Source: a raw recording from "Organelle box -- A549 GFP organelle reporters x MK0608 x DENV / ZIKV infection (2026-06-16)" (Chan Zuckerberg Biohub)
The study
Live A549 human lung adenocarcinoma cells carrying a GFP organelle marker and an mCherry virus reporter are filmed with or without virus, and with MK-0608, an inhibitor of viral genome replication, or its solvent DMSO.

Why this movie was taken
It is one field of well D1 (dengue virus plus 30 uM MK-0608), one of 16 fields in a collection comparing uninfected and infected cells with each treatment. Fields may overlap and are not independent replicates. Top left: GFP-SEC61B, marking endoplasmic reticulum. Top right: label-free phase, one plane. Bottom left: mCherry pAL40, a dengue infection sensor; from general knowledge, such sensors sit on the endoplasmic reticulum and move into the nucleus once cut by viral protease. Bottom right: merge, GFP green, mCherry magenta. There are only 4 frames, at 0, 6, 12 and 18 h after the first; filming began a few hours after virus was added, dose not given. Scale 0.353 µm per pixel. GFP is a maximum projection that may not span the cells' whole depth. Display uses gamma 0.7 and fixed contrast, so the brightest parts can saturate; bleaching, drift and focus are uncorrected. Cells can move, divide or detach unseen between frames.

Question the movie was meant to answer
In cells given dengue virus and MK-0608, what do the sensor, the endoplasmic reticulum marker and the cells do over 18 h?

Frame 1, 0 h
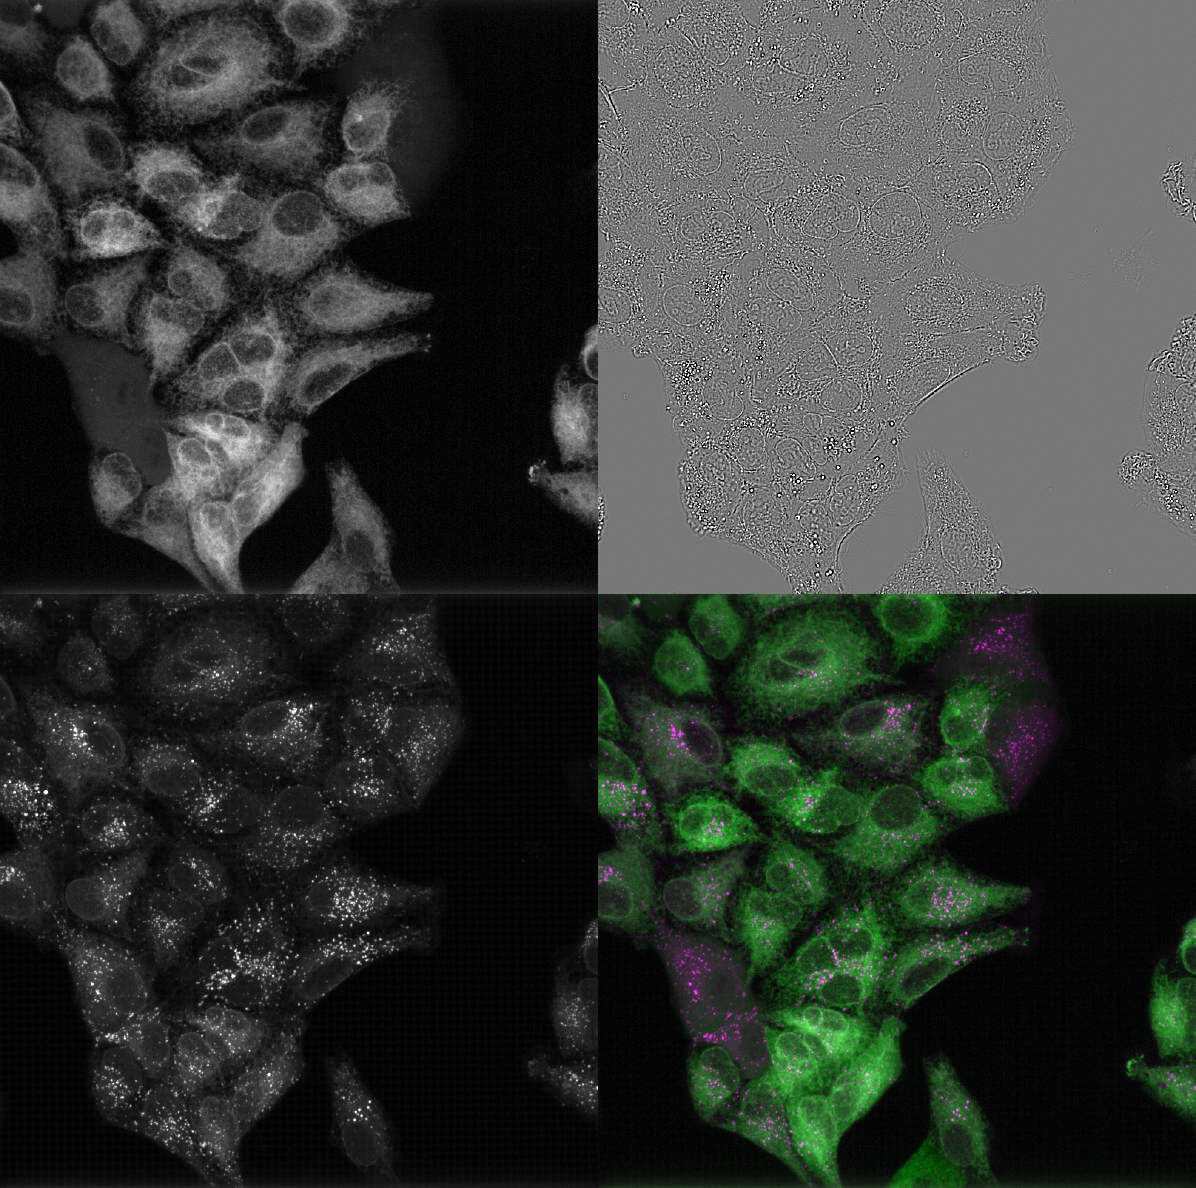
These A549 cells, an epithelial-type lung carcinoma line, carry a test for dengue in the organelle where the virus would replicate. After entry, the dengue genome is translated at the endoplasmic reticulum (ER), its NS2B-NS3 protease cuts the viral polyprotein, and its polymerase copies RNA in pockets of ER membrane. MK-0608, a nucleoside analogue, should block that copying, leaving only the incoming genomes to make protease. The experiment asks whether so little protease can release the sensor into nuclei, and whether the ER and the cells stay normal.

At this point the cells look healthy and show no clear sign of sensor cleavage. They form a spread, adherent island with a free edge. SEC61B, part of the protein-translocation channel, outlines the nuclear envelopes and a fine network reaching the periphery, without obvious collapse or large clumps. A few cells have almost no SEC61B signal yet carry the sensor, so expression of the two constructs is uneven.

The sensor shows a faint cytoplasmic and nuclear-rim signal, fitting ER anchoring, plus many bright perinuclear puncta. These are probably lysosomes retaining degradation-resistant mCherry, rather than viral structures. Nuclei remain comparatively dark, which fits effective drug, uninfected cells or simply too early a stage.

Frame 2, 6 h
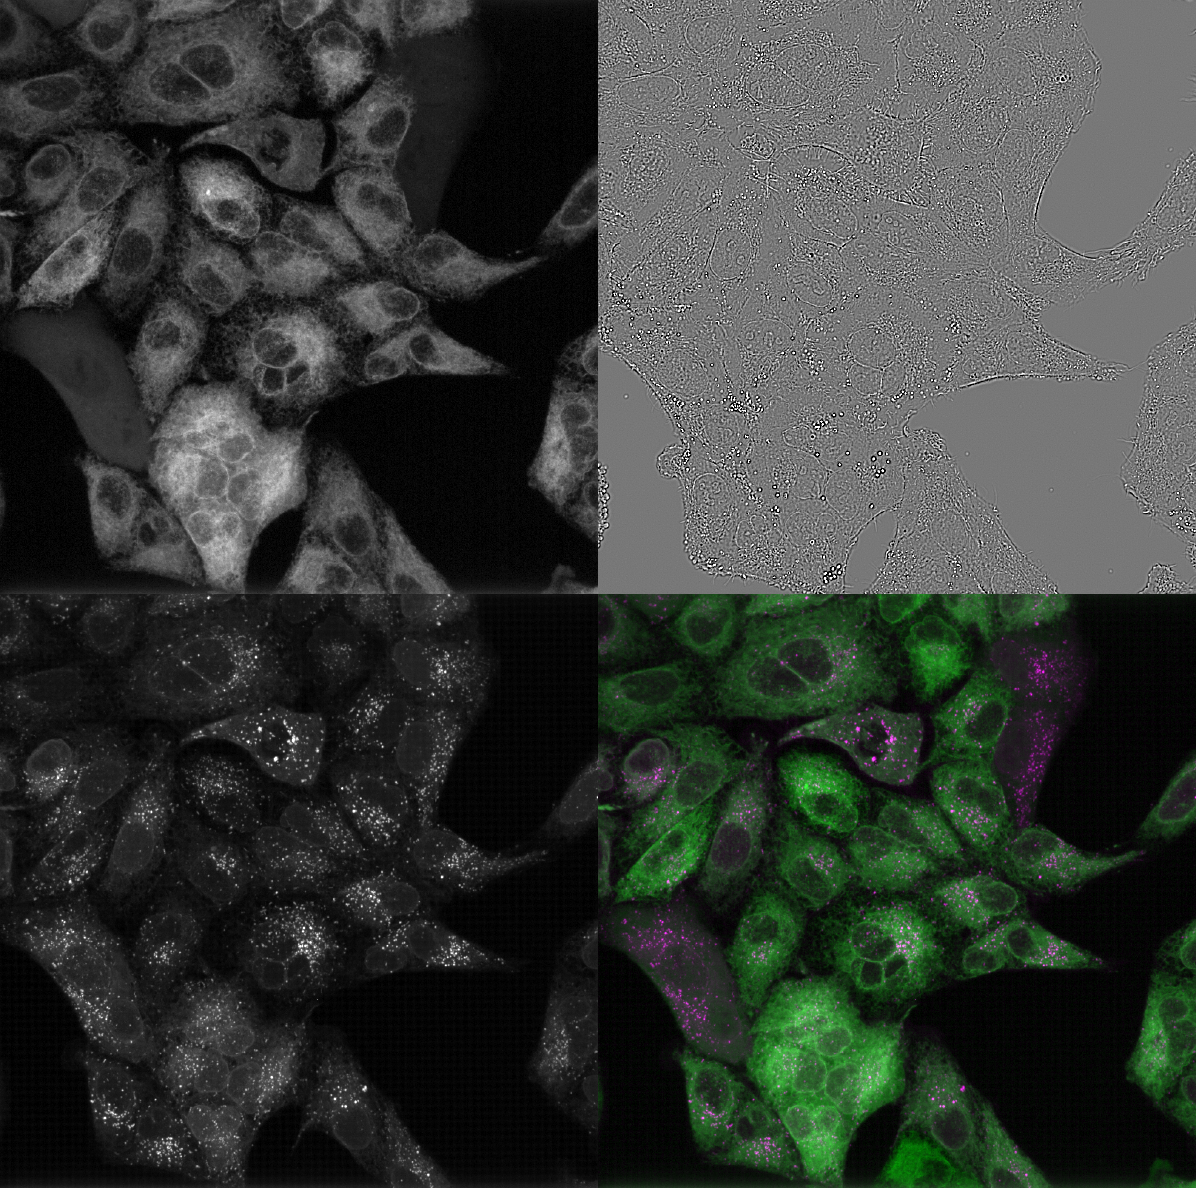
The cells keep moving without clear evidence of sensor release. Over these 6 h they rearrange within the island, and cells along its free edge extend long tapered protrusions, so motility and adhesion persist. Most nuclei stay darker than or close to the surrounding cytoplasm in the sensor channel, and the perinuclear puncta remain. In the dengue wells given only DMSO, some nuclei have already filled by this time (about 13 and 5 in two fields), so virus alone can produce release this early. The quiet here therefore fits MK-0608 keeping protease scarce, although local infection is not measured.

Most cells retain a SEC61B network and intact nuclear envelopes. The exception is an angular cell in the upper island that has drawn away from its neighbours. Its SEC61B is smooth, no continuous nuclear rim is left, and a ragged dark patch excludes both SEC61B and sensor, with the sensor clumps scattered around it. It is probably in early mitosis, with ER kept out of the condensed chromosomes; a cell with a similar dark, rimless centre occurs without virus. Stress is less likely but not excluded.

Multinucleate cells were already present at 0 h, so they are not evidence of virus-induced fusion. The crowded lower group was made of separate spindle-shaped cells at 0 h, so it is probably overlapping cells too.

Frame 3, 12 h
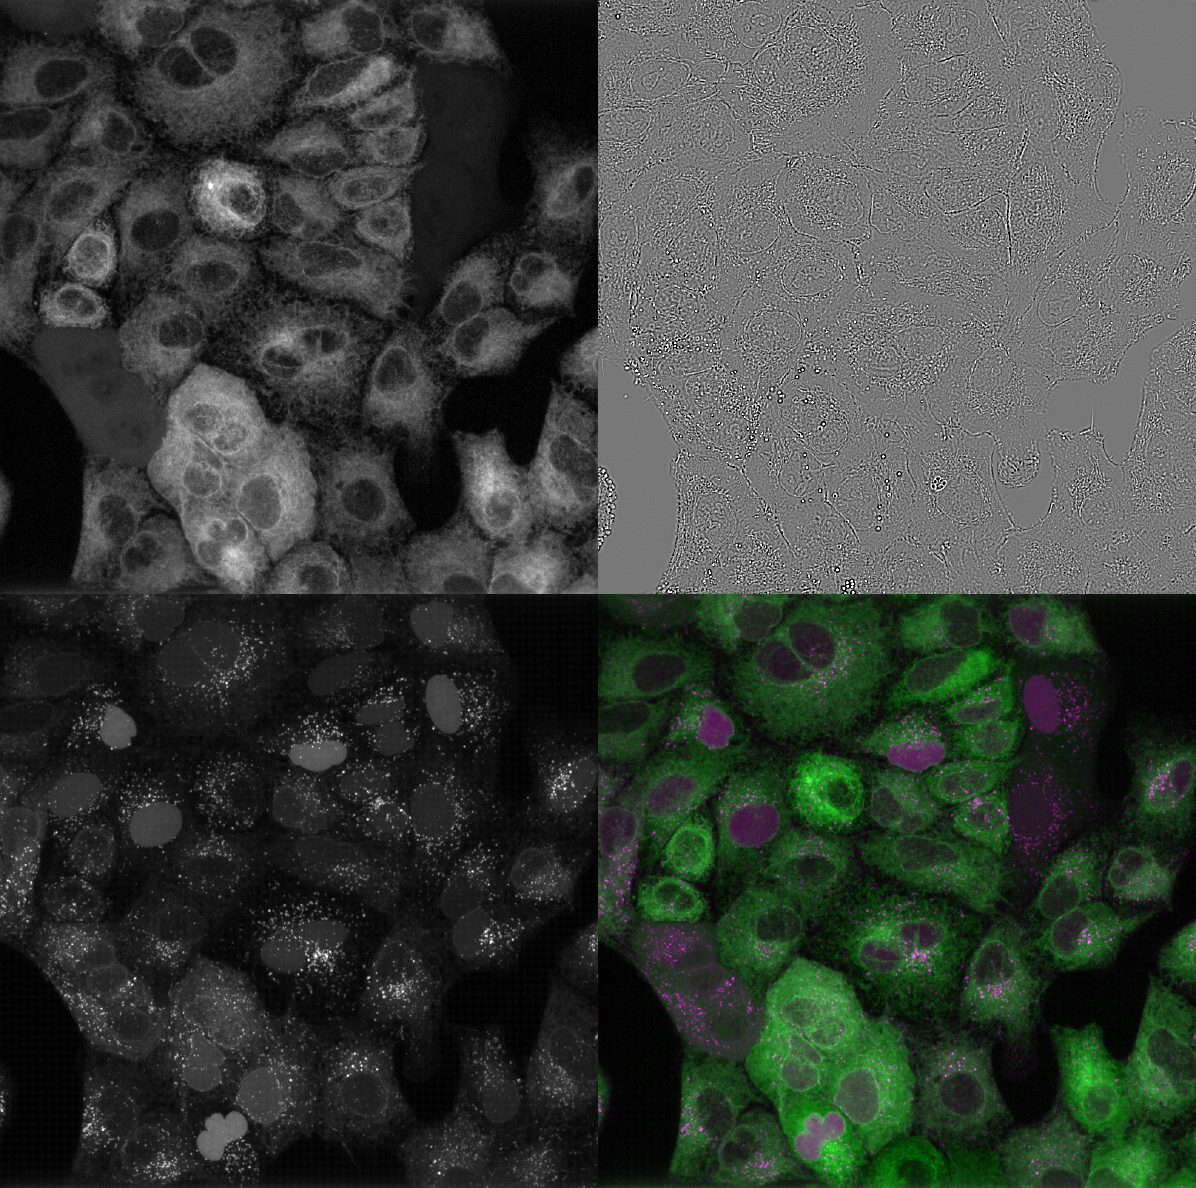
Dengue protease has probably become active in a subset of cells despite MK-0608. The sensor now fills several nuclei evenly, at least five of them strongly, while others are intermediate or still dark. Cleavage would free the mCherry part from the ER for nuclear import, and the cell-to-cell spread fits differing infection or sensor levels. Background cleavage is an unlikely source, because nuclei in uninfected wells with or without the drug stay mostly unfilled over the same time. In the dengue wells given only DMSO, most nuclei are already filled by now, so release here looks later and sparser. Protease made from incoming genomes could accumulate cut sensor slowly, or the drug may be letting some copying through; this field cannot separate these.

Most sensor-positive cells stay spread with intact SEC61B nuclear rims and networks. They lack the large SEC61B masses that sit beside many nuclei in the DMSO-treated dengue wells; one lobed, strongly filled nucleus in the lower group does curve around a compact SEC61B focus. One strongly positive nucleus belongs to a cell nearly lacking SEC61B, so release does not require high marker expression. Puncta persist beside filled nuclei.

The crowded lower group now shows borders between cells, supporting crowding over fusion. The angular cell can no longer be identified, so whether it divided is unknown.

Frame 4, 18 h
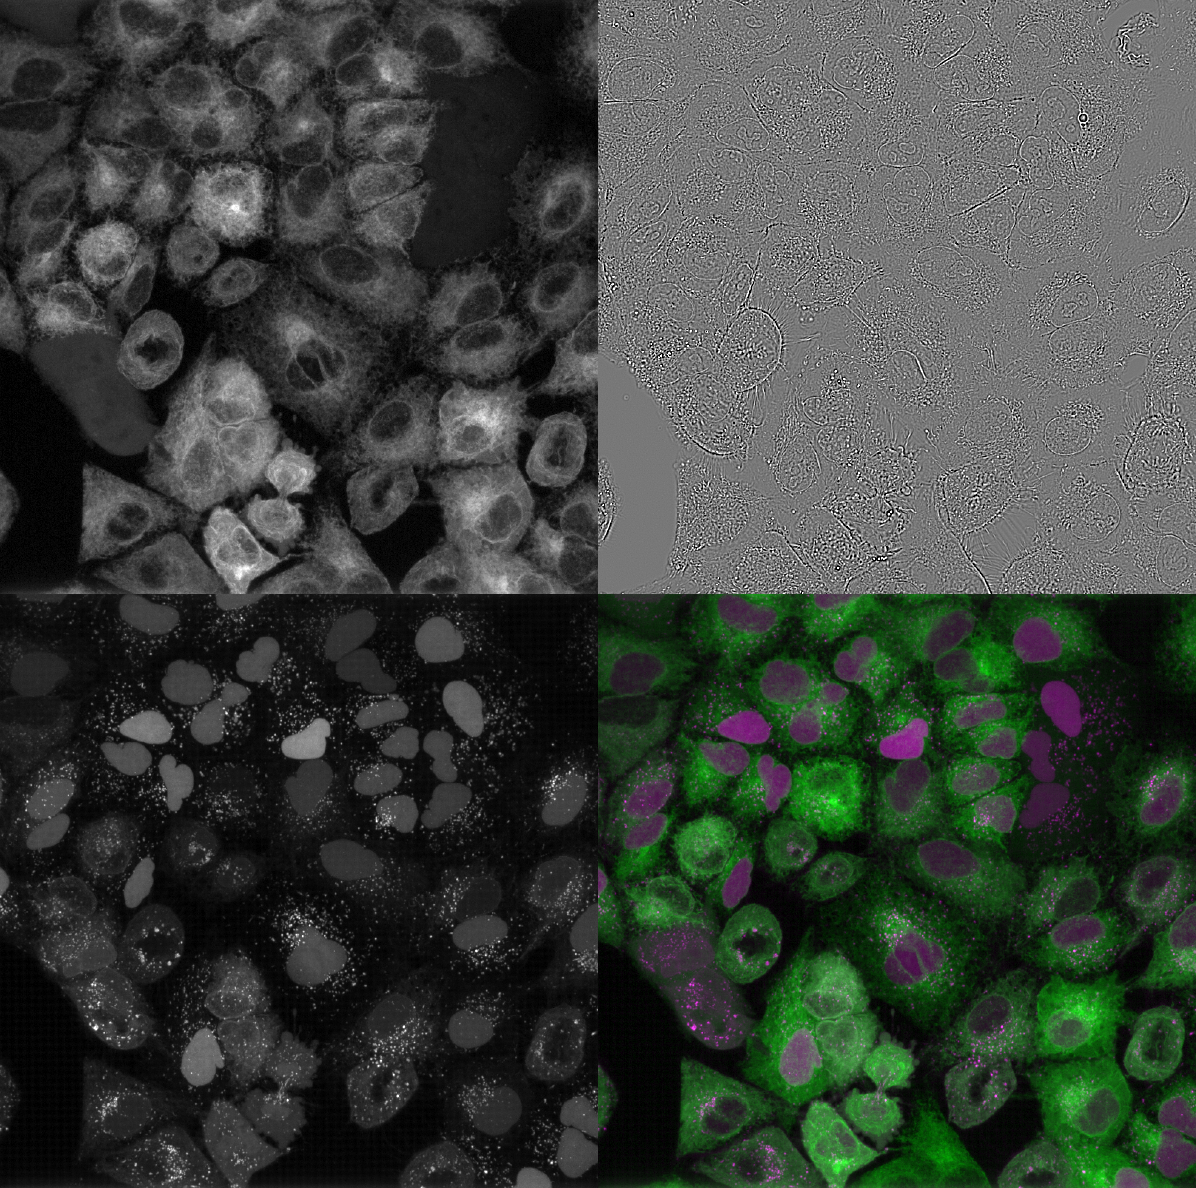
Sensor release becomes widespread rather than staying in a few cells. About 37 nuclei now hold even sensor signal, roughly two thirds of those in view and most of the upper island, including the large multinucleate cell in the middle and several nuclei in the SEC61B-poor region at its edge. The nuclei filled first have brightened further, about 1.6 to 1.9 times, so cut sensor is still accumulating. Uninfected wells with or without drug show no such filling, so viral protease is the likely cause, from incoming genomes or from replication that escapes MK-0608. Part of the lower island, including a SEC61B-poor cell, remains unfilled.

Most sensor-filled cells keep SEC61B networks and nuclear rims, with only small juxtanuclear foci like those present at 0 h. Dengue cells given only DMSO instead gather SEC61B into large masses beside their nuclei. In other work, Zika concentrates ER there as its main replication compartment (PMC10754076), so MK-0608 is probably holding back this step more than sensor release.

In the lower island two small, blebbing cells joined by a narrow bridge are probably finishing division: sensor fills their cytoplasm and is only slightly richer in the nuclei. Nearby rounded cells with rimless dark centres are probably in mitosis, where envelope breakdown would disperse nuclear sensor. Beside the pair, what is probably the cell with the lobed, strongly filled nucleus at 12 h has shrunk, and its sensor now spreads through nucleus and cytoplasm, although SEC61B still outlines the nucleus. Its envelope may have opened in mitosis or become leaky as the cell fails.

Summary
Dengue translates its genome at the ER, where its protease can cut the ER-anchored sensor and free mCherry to enter nuclei. MK-0608 should block genome copying and so limit protease.

At 0 and 6 h, sensor sat in faint ER-like signal and perinuclear puncta, probably lysosomal, and no nucleus was strongly filled. By 12 h about ten nuclei were filled, at least five of them strongly. By 18 h about 37 were, including most in the upper island, while release in the lower island was patchier.

SEC61B networks and nuclear envelopes stayed largely intact, including in most sensor-positive cells. An angular cell at 6 h had lost its nuclear rim, probably in early mitosis, and its fate is unknown. Cells kept moving, the island became more crowded, and at 18 h a bridged pair was probably finishing division near several probable mitotic cells. Release came late, varied between neighbours and was not accompanied by large-scale ER gathering or widespread cell loss.

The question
Largely answered for what happens, less so for why. The sensor went from mainly cytoplasmic (0, 6 h) to nuclear in a subset (12 h) and then in about two thirds of nuclei (18 h). The ER marker kept its general organization, and most cells stayed attached, with probable division at 18 h.

Comparison wells narrow the cause. Uninfected cells, with DMSO or with MK-0608, show at most a few weakly raised nuclei, so background cleavage or a drug effect is unlikely. In two dengue fields with DMSO, release begins by 6 h, and about 46 and 33 nuclei are filled by 12 h, against 10 here and 12 in a second MK-0608 field. MK-0608 therefore appears to delay release by roughly 6 h without preventing it. With DMSO, many infected cells also gather SEC61B into a large mass beside the nucleus, which is not seen on that scale here. In published live imaging of dengue, a similar sensor began moving at about 8 h after infection, and its nuclear signal correlated with perinuclear ER signal (PMC9640912); here the two are largely uncoupled.

Whether the protease comes from incoming genomes or from replication escaping the drug is not settled. Incoming yellow fever genomes are translated within hours (PMC7157815), and half-inhibiting doses of MK-0608 for flaviviruses are reported at about 5 to 15 µM (PMC4862633), so 30 µM may leave some copying. Each condition is one well here, so viral RNA measurements and repeat wells are needed. Six-hour gaps also hide when each cell switched.

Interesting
1. Release is regional. At 18 h the upper island is mostly positive, while many lower cells are dim. This could reflect related cells sharing sensor levels, local infection or cell-cycle state; mitotic cells would lose nuclear sensor in any case. The pattern is fairly clear, its cause is not. Lineage tracking with viral RNA staining would test it.

2. A cell with strong SEC61B and a bright spot beside its nucleus, probably the same cell from 6 to 18 h, keeps a dim nucleus among positive neighbours. Small spots like this are present in other cells at 0 h, so the spot alone does not mark infection, unlike the larger masses in infected cells given DMSO. The cell may be uninfected or low in sensor. Identity is moderately sure, the cause of low release is a guess. Viral RNA staining of that cell would test it.

3. In the lower group a lobed, strongly filled nucleus at 12 h seems to lose its sensor by 18 h: a shrunken cell in the same place, also with a lobed nucleus and a bright SEC61B focus, has sensor spread evenly through it. Mitosis between frames, a leaky nuclear envelope or early death could explain this. Identity is probable, the mechanism is a guess. Imaging every few minutes with a DNA marker and a death dye would test it.

